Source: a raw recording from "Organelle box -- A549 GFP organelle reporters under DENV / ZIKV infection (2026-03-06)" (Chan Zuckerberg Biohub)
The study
Live A549 human lung adenocarcinoma cells, each well carrying one of six GFP-tagged organelle markers, were imaged in 3D every 6 hours in two uninfected wells, a Dengue-virus well and a Zika-virus well. The archive gives no virus dose.

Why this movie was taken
It is one field of an uninfected control well (A2) in a collection that allows organelles to be compared with and without infection; it was not chosen for what it shows. Left: GFP-tagged TOMM70, a marker for the mitochondrial outer membrane, as the archive's maximum projection, which may not span the cells' whole depth; gamma 0.7, and the brightest parts can saturate. Right: label-free phase reconstructed from brightfield, one plane. Spinning-disk confocal, 0.353 µm per pixel. Four frames, at 0, 6, 12 and 18 h after the first; in infected wells, filming began a few hours after virus was added. Frame 3 is listed as having no cells in focus and is shown black (presumably the third, 12 h). Cells can move, divide or detach unseen between frames. Contrast is fixed; bleaching, drift and focus are not corrected.

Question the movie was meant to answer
Without virus, how do the number, shape and arrangement of the cells, and the brightness and layout of their mitochondria, compare between the usable frames?

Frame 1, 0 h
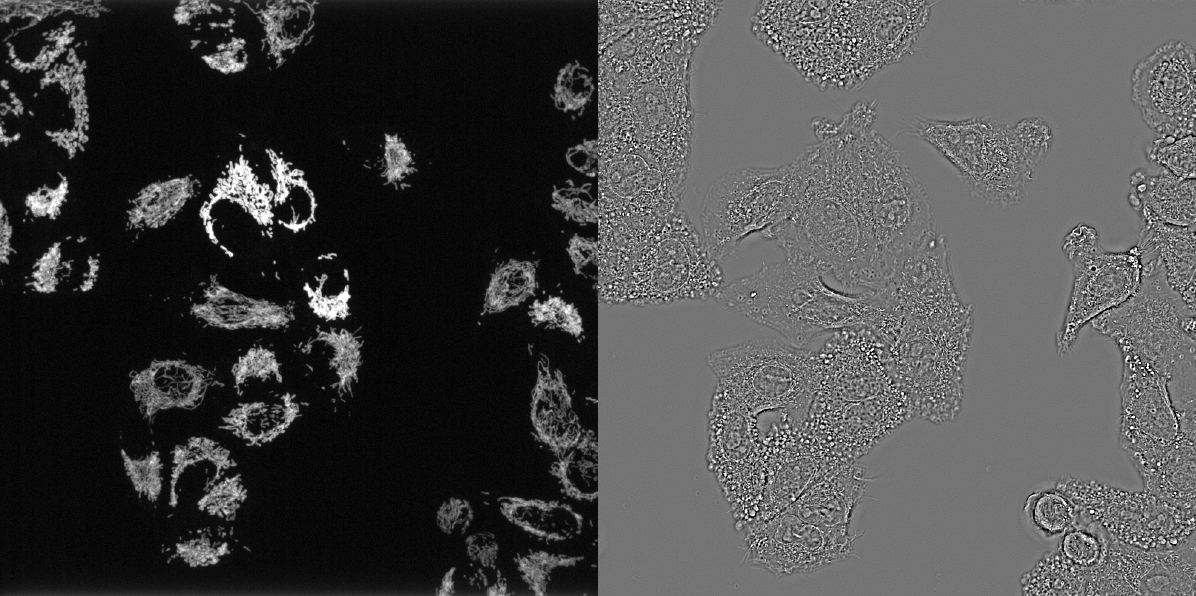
These A549 cells, epithelial cells from a human lung adenocarcinoma, carry GFP on TOMM70, an outer-membrane receptor that helps bring cytosolic proteins such as metabolite carriers into mitochondria. In other work, TOMM70 also takes part in MAVS antiviral signalling. Mitochondria normally fuse, divide and travel along microtubules, so their layout reflects both metabolism and cell shape. With no virus here, the series asks how far growth, migration and division alone alter that layout over 18 h.

At the start the culture is subconfluent: flat, spread cells adhere in islands separated by bare substrate. Most look healthy, with mitochondria forming filamentous networks that ring the nucleus or cap one side of it, while the thin outer cytoplasm seen in phase holds few. Elongated cells align their tubules with the long axis. The granular cytoplasm probably includes lipid droplets and other vesicles.

TOMM70 signal already varies between neighbours. Three central cells are far brighter, with mitochondria that look thicker and shorter; uneven tag expression is likely, although saturation exaggerates the thickness. Two adjacent rounded cells at the edge of the lower-right island keep dim, compact mitochondria; they may be dividing, recently divided or loosely attached, and one frame cannot decide. A few cells also carry rounded, bleb-like protrusions, so such features occur without infection.

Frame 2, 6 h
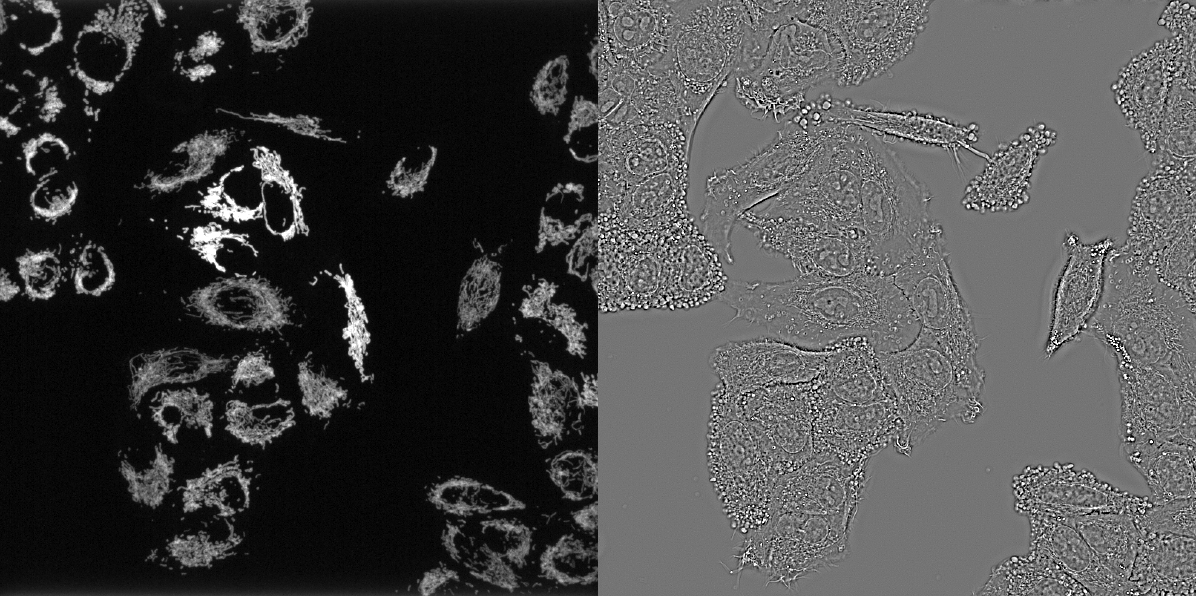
The uninfected culture keeps moving and growing, and its mitochondria follow each cell's shape. About 45 cells or part-cells are now in view against about 38, and the cells cover about two thirds of the substrate rather than just over half. The upper and left islands have joined across the gap between them; a smoothly concave free edge beside the join suggests actomyosin tension. A spindle-shaped cell now lies on open substrate, its mitochondria drawn into parallel strands. A thin process links it to the lone cell nearby, so it may be that cell's daughter or may have crawled out of an island.

Four strongly TOMM70-bright cells replace the original three. The likeliest explanation is that the left cell of the upper pair divided unseen and passed its high tag level to both daughters: its single nucleus, about 20 µm across, has given way to two of about 13 µm in adjacent bright cells. The fourth bright cell has elongated at the island's right margin, and its mitochondria with it.

The two rounded cells at lower right are gone, and two adjoining flat cells with spread, similarly dim networks occupy that area. That fits daughters respreading after mitosis, though detachment or migration remains possible. In the central island, a cell whose tubules ran lengthwise now spreads them around an oval nucleus. Mitochondria remain largely filamentous, with no general fragmentation or collapse.

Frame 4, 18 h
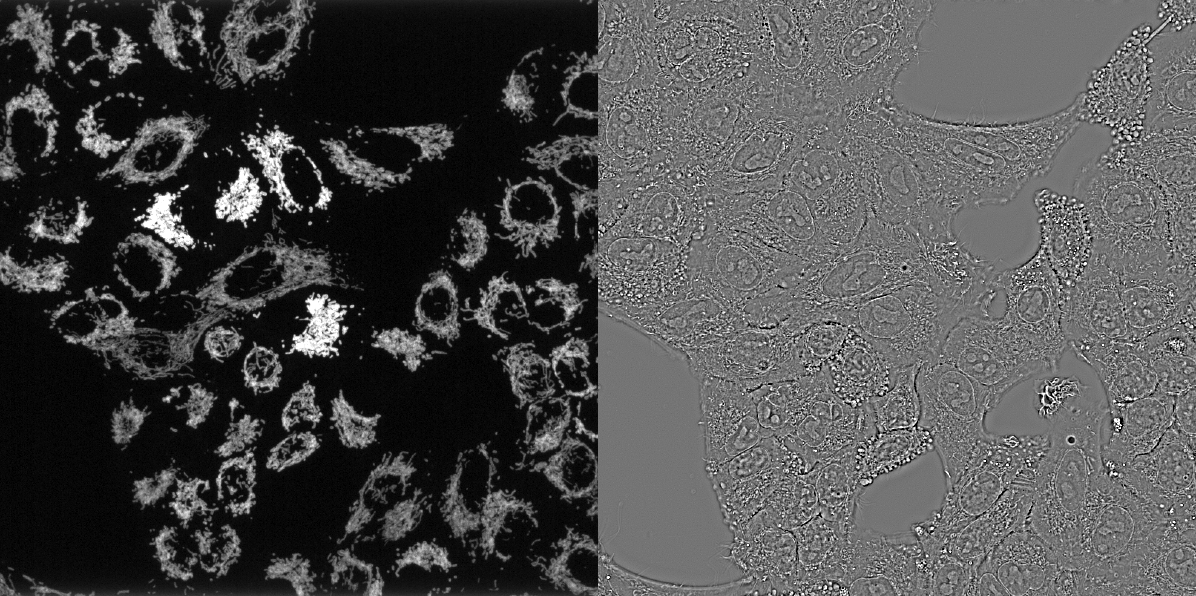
The uninfected culture has grown toward confluence. The separate islands have merged into a nearly continuous sheet with scattered gaps, covering roughly 85% of the field. I count about 58 cells or part-cells, roughly half as many again as at the start, which fits proliferation plus perhaps some immigration. Average area per cell stays near 650 µm², so the sheet extends mainly by adding cells. Free edges curve inward between anchored cells, again suggesting actomyosin tension. A broad cell body now bridges two islands where the spindle cell and its lone neighbour lay. Two elongated nuclei lie side by side within one surround of mitochondria, so it is either binucleate or two tightly apposed cells.

Four TOMM70-bright cells persist, consistent with a stable, cell-specific tag level. The one that was stretched along the margin is now enclosed by neighbours but broad, with a rounder nucleus and its mitochondria gathered into a dense, wide cluster on one side. Two small adjacent cells below carry cage-like mitochondria, possibly recent sisters.

Mitochondria vary from long filaments in large cells to shorter, denser elements in small, packed cells, without uniform collapse or general brightening. In one gap, a flat cell extends a thin lamella ending in crumpled folds without TOMM70, probably ruffled or retracting membrane; a dead remnant stuck to it is less likely. Without the 12 h view, the timing stays unknown.

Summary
Uninfected A549 cells proliferate and migrate, and their mitochondria, marked by TOMM70 in the outer membrane, follow each cell's changing shape. In other work, microtubule transport, fusion and fission set this layout; none is resolved at 6 h intervals. At 0 h, flat cells form separate islands with mostly filamentous mitochondria around or beside the nucleus, and two rounded cells sit at lower right. By 6 h the upper and left islands have joined, a spindle-shaped cell holds mitochondria in parallel strands, and two flat, dim cells occupy the rounded cells' place. Three strongly TOMM70-bright cells have become four, probably through an unseen division. The 12 h frame is unusable. By 18 h the islands have merged into a nearly continuous sheet with scattered gaps. Small, closely packed cells carry compact mitochondria, while broad cells keep spread filaments. A flat cell reaches into one gap with a crumpled lamella; no cell is clearly dead. Considerable reshaping of cells and mitochondria therefore occurs without virus as the culture grows and crowds.

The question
The movie answers this partly, from 0, 6 and 18 h. I count about 38, 45 and 58 cells or part-cells, a rise of about a fifth by 6 h and half by 18 h. This is no faster than the roughly 24 h doubling reported for A549 [PMC7781920], so division alone could explain it, but immigration cannot be excluded. Cells cover just over half, two thirds and then roughly 85% of the field, at a steady average near 650 µm² per cell, with both small, packed and broad, spread shapes. TOMM70 brightness differs more between cells than between times: the median signal over mitochondria hardly changes, while three, then four, then four cells are very bright. Saturation and uncorrected focus prevent finer comparison. Mitochondria stay mainly perinuclear and filamentous, with shorter or clustered forms in some cells and no general collapse. One field gives no well-to-well variation and no infection effect.

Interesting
1. The TOMM70-bright cells probably form a small lineage with inherited high tag expression. They stay near one another and rise from three to four as one large nucleus gives way to two smaller ones; I am moderately sure. Their thicker-looking mitochondria could reflect saturation or an effect of excess TOMM70. Frequent imaging would trace descent; unsaturated imaging with an independent mitochondrial dye, plus sorting by GFP level, would test the shape.

2. Mitochondrial layout may follow cell shape more than enclosure by neighbours. The bright cell at the central island's margin has a short cluster at 0 h, a long strand at 6 h when the cell is stretched, and a wide cluster at 18 h when enclosed but broad, assuming it is the same cell; the area its mitochondria occupy does not shrink from 6 to 18 h. I am moderately sure of the association, not of its cause. Micropatterned cells of set shape and area, with and without microtubule disruption, would test it.

3. Bright granules in phase become somewhat denser by 6 h, then sparser across the sheet by 18 h, while raised, partly free-standing cells stay studded with them. They probably track cell thickness, and many that bead free edges may be surface blebs rather than lipid droplets. Lipid consumption is not shown, and the single phase plane could have shifted; I am unsure. Lipid-droplet staining with 3D phase imaging would decide.

